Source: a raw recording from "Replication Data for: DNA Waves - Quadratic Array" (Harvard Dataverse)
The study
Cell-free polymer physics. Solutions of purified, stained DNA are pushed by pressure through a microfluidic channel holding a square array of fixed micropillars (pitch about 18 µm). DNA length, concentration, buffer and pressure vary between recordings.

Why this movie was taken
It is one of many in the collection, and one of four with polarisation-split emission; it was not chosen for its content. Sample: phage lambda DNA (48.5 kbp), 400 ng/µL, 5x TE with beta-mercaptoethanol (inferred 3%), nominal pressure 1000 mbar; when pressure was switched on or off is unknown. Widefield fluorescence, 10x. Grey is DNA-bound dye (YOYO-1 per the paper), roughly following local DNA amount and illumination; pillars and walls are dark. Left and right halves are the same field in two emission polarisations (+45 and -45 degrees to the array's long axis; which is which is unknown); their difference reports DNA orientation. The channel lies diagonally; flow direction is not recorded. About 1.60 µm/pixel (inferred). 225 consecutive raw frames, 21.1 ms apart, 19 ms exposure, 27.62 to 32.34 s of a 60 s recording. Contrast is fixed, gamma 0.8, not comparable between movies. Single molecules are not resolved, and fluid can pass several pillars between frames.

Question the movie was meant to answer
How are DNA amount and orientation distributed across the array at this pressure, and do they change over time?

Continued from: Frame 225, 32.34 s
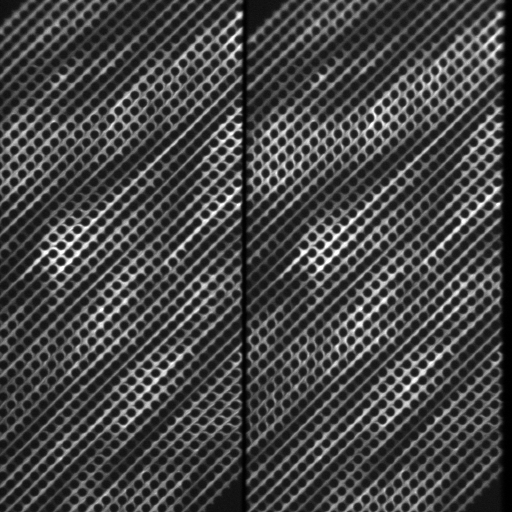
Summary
This cell-free system forces overlapping, flexible lambda DNA coils through a pillar lattice. In related arrays such DNA forms travelling waves of concentration and orientation, attributed to elastic rather than inertial instability [PMC10893274, PMC10603618]. That is the probable driver here; the movie shows only DNA amount and orientation.

DNA is already unevenly distributed at 27.62 s, in straight lanes, patches linked around posts and depleted bands, and opposite tilts already coexist. The amount pattern drifts toward the channel's lower end at about ten pillars per second (0.2 mm/s), while domains gain, lose or exchange tilt. A new opposed pair is strong by 29.39 s, with a depleted wedge between them by 29.66 s. The overall balance then changes: left-dominant tilt covers most tilted area from about 28.2 to 29.7 s, right-dominant tilt from about 30.5 s onward.

Later, lane DNA repeatedly becomes linked patches. A knot and beaded segment at 30.65–30.78 s spread into a patch by 31.12 s, then into two oppositely tilted branches by 31.41 s, which collapse by 31.90 s. A streak entering at about 31.8 s at nearly 2 mm/s slows stepwise and forms a compact patch by 32.34 s. Chains probably accumulate where links slow them, spread sideways and drain back into lanes. No steady pattern is reached.

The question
DNA amount is strongly uneven: local brightness varies by about a third of its mean, across the array and over time. Orientation is uneven too. Flat strands are stronger in the left half and steep strands in the right, with strand tilt and polarisation agreeing, so the difference is molecular rather than just brightness. Left-dominant domains as a whole lean to the opposite side of the channel axis from their strands; right-dominant ones lean the other way, less consistently. Both amount and orientation change continuously: compare 27.62, 28.78, 29.90, 31.12 and 32.34 s. Left- and right-dominant areas go from about 23% and 4% of the array at 29.39 s to 3% and 17% at 32.34 s.

The movie answers clearly that distributions vary in space and time, but only partly how. Polarisation is uncalibrated, fluid velocity is unseen, and incoming solution can mimic local change. A companion recording at 25 mbar also has rich and depleted bands, but its orientation contrast is about five times weaker and its pattern drifts only about one pillar per second, so strong tilt and rapid change accompany the higher pressure. Two pressures cannot locate a threshold, and unknown switching times leave a start-up transient possible.

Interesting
First, enriched lanes become linked patches (30.65–31.12 s; 31.73–32.34 s), and some then split into opposite tilts. After 30.9 s the first patch's lanes keep a nearly constant total while the source lane fades, which favours sideways transfer. In other recordings of square arrays, DNA accumulates in, and is shed from, paired vortices in the gaps between pillars [PMC10893274]; the links could be such gaps filling and emptying. I am fairly sure of the sequence, but unsure of the cause. Tracer beads imaged faster, plus sparse labelled chains among unstained DNA, would separate slowing, vortex filling and sideways transfer.

Second, opposite tilts follow one another within a band (28.04, 30.11, 32.17 s), and the array's balance of tilts reverses near 30 s, perhaps as an elastic wave of alternating deflection. Circular pillars elsewhere give two wave types mirrored about the channel axis with equal probability [PMC10603618]. The pattern changes within about 0.3–0.4 s, faster than the 1.43 s relaxation time reported for lambda DNA there, so chains probably cannot relax between changes. I am confident of the alternation, less so of a wave. Calibrated polarisation with velocimetry, over a longer recording and varying pressure and DNA length, would test whether its timing follows chain relaxation.

Third, compact spots stay at posts while domains pass (27.8–28.5, 29.4–29.9, 30.6–30.9 s). They could be snagged chains, end-joined lambda concatemers, debris, or DNA gathered in a stagnant zone at the post. Confidence is low to moderate. Higher magnification, DNase treatment, and heating with rapid cooling to separate cohesive ends would distinguish these.

